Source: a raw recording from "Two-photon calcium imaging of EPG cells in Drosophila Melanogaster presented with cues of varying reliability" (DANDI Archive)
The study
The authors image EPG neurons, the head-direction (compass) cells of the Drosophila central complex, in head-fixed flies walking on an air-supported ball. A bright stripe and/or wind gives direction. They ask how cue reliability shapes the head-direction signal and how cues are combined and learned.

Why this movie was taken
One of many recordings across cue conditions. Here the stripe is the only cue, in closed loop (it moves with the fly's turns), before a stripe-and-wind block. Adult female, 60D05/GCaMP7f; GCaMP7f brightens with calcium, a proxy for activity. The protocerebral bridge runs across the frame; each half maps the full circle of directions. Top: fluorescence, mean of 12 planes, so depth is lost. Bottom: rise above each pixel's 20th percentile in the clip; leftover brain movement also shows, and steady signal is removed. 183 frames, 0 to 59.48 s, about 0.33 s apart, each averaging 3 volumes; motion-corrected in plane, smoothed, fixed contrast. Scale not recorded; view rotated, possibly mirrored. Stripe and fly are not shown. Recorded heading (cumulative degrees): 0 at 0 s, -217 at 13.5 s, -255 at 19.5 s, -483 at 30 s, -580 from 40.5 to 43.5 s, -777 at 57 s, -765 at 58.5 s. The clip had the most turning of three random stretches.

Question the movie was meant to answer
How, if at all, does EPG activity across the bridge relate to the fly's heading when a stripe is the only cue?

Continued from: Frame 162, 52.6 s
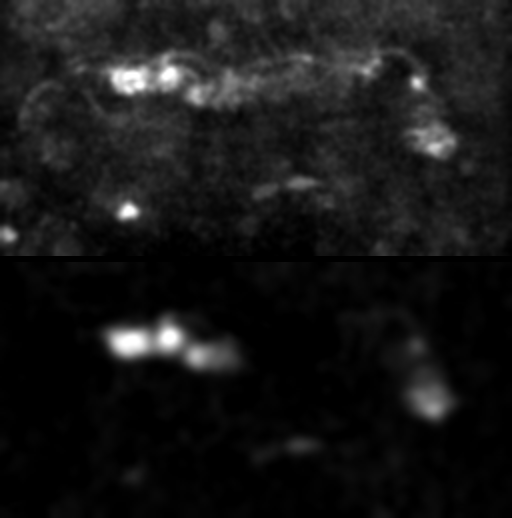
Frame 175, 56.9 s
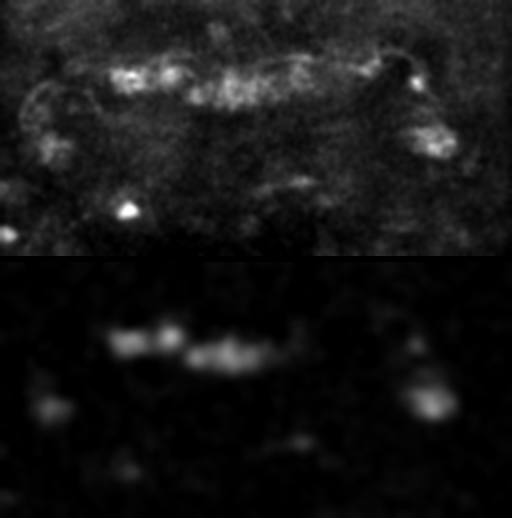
The EPG bump is starting its third seam crossing, after another stall near the end of the lap. It creeps forward until 53.6 s, slips slightly back by 55.6 s, then steps forward to 56.2 s and a little further by 56.9 s. In the first half, the two middle glomeruli lose much of their calcium, while those beside the midline fill in, with a faint trace reaching the other half. The first half's outer end switches on weakly, as the single-bump reading predicts, and the opposite outer end stays active. Turning input is probably recruiting EPGs across the seam before inhibition silences the trailing ones, so activity is spread widely with a low peak. The paired signal below the bridge weakens, as on earlier crossings.

Heading kept falling through the stall, from -717 degrees at 54.0 s to -739 at 55.5 s, and has just about reached -777. The bump therefore goes from level to about 35 degrees behind. It lagged by a similar amount in this sector near 3 s and again near 25 s, so the lag seems tied to this part of the ring rather than to slow drift. The offset stays within about one glomerulus over two laps.

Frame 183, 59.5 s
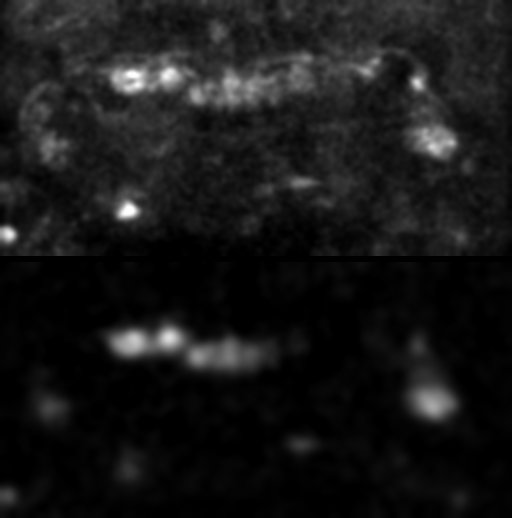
The EPG bump advances a little further into the seam, then turns back, ending slightly behind its position at 56.9 s. Until 57.8 s the first half's middle glomeruli dim, while its outer end and the glomeruli beside the midline brighten. From 58.2 s this reverses steadily: the middle glomeruli regain strong calcium, the outer end and midline fade, and weak activity appears just inward of the second half's outer end. The paired signal below the bridge dims and returns in step.

Recorded heading also reverses, from -777 degrees at 57.0 s to -765 at 58.5 s. Probably a counter-turn re-excited the EPGs just left behind. With the small reversal near 46 s, this is the second recorded counter-turn matched by a bump retreat, and again the bump's retreat is larger, nearly 40 degrees by 59.5 s, though the last second has no recorded heading. The lag seen at 56.9 s largely closed by 57.8 s, so it was not a lasting drift of the offset.

Overall, the bump tracks heading approximately over two laps, but this recording cannot separate stripe from self-motion input.

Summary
EPG neurons form a ring network in which, from other work, local excitation and broad inhibition sustain one activity bump, turning signals shift it and visual landmarks anchor it; in the bridge it appears as two bumps, one per half (PMC5440168). Here the paired calcium peaks shifted together throughout. From its starting pattern at 0 s the bump crossed the seam, where the two ends of each half represent neighbouring directions, from about 3 to 10 s, lighting both ends of both halves. It was about half a circle around by 13.1 s, wavered and jumped between 13.4 and 17.6 s, and regained its starting pattern around 23 to 25 s, where it stalled. A second lap followed: seam crossing from about 27 to 33 s, slow progress and wandering from 36 to 43.5 s, and a quick advance, retreat and recovery from 44.8 to 47.4 s. It stalled again near 54 to 55.6 s, began a third crossing by 56.9 s, then turned back after 57.8 s. The same glomeruli were recruited in the same order on both laps, probably by turning input exciting EPGs on the leading flank while inhibition silenced the trailing ones.

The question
Largely yes for tracking; the stripe's role is unresolved. With heading recorded every 1.5 s, the bump moved about 730 degrees for 765 of turning, close to one-to-one. The difference between bump and heading stayed within about one glomerulus (45 degrees), with a spread near 19 degrees. Closely matching patterns recurred one turn apart in heading, to within about 20 degrees: for example 7.5 and 29.7 s, 16.3 and 45.4 s, 19.9 and 50.0 s. Recorded counter-turns near 46 and 58 s came with bump retreats. Tracking is looser moment to moment: changes over 1.5 s correlate only about 0.4 with heading changes, and the bump wandered by over half a glomerulus while heading stayed at -580 degrees. Closed loop with no dark or shifted-stripe condition leaves stripe and self-motion input inseparable.

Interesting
1. The two copies are unequal in a position-dependent way. One inner glomerulus of the second half is very bright near 9.5, 33 and 46.1 s, and that half is dim at 17.6 and 47.4 s. The difference persists when the rise is divided by each glomerulus's own baseline, so reporter level alone is a poor explanation; uneven sampling or overlying tissue is likely (moderately sure), and unequal EPG drive is possible. A calcium-insensitive co-label and comparison across flies would help.

2. The mismatch with heading partly repeats on both laps. The bump lags by 30 to 40 degrees near the seam at 3, 25.5 and 55.5 s, and leads by 20 to 30 near 18 to 21 s and 48 to 51 s. In between, at headings near -220 to -235 degrees after removing full turns, it jumps and wavers by up to 50 degrees for recorded turns of 15 or less. An uneven map from heading to bump, or uneven sampling of glomeruli, could do this, as could a locally unstable bump or turns missed between samples (low confidence). Heading at imaging rate and imposed stripe rotations would test these.

3. Structures below the bridge are also tuned to heading. A paired signal appears at 0, 24.8 and 52.6 s, and a spot at the edge of the field, below the first half's outer end, rises strongly from about 5 to 13 and 28 to 36 s. They are probably EPG processes or cell bodies, the pair perhaps in the ellipsoid body (fairly sure of the tuning, unsure of the identity). Plane-by-plane imaging or single-cell labelling would identify them.

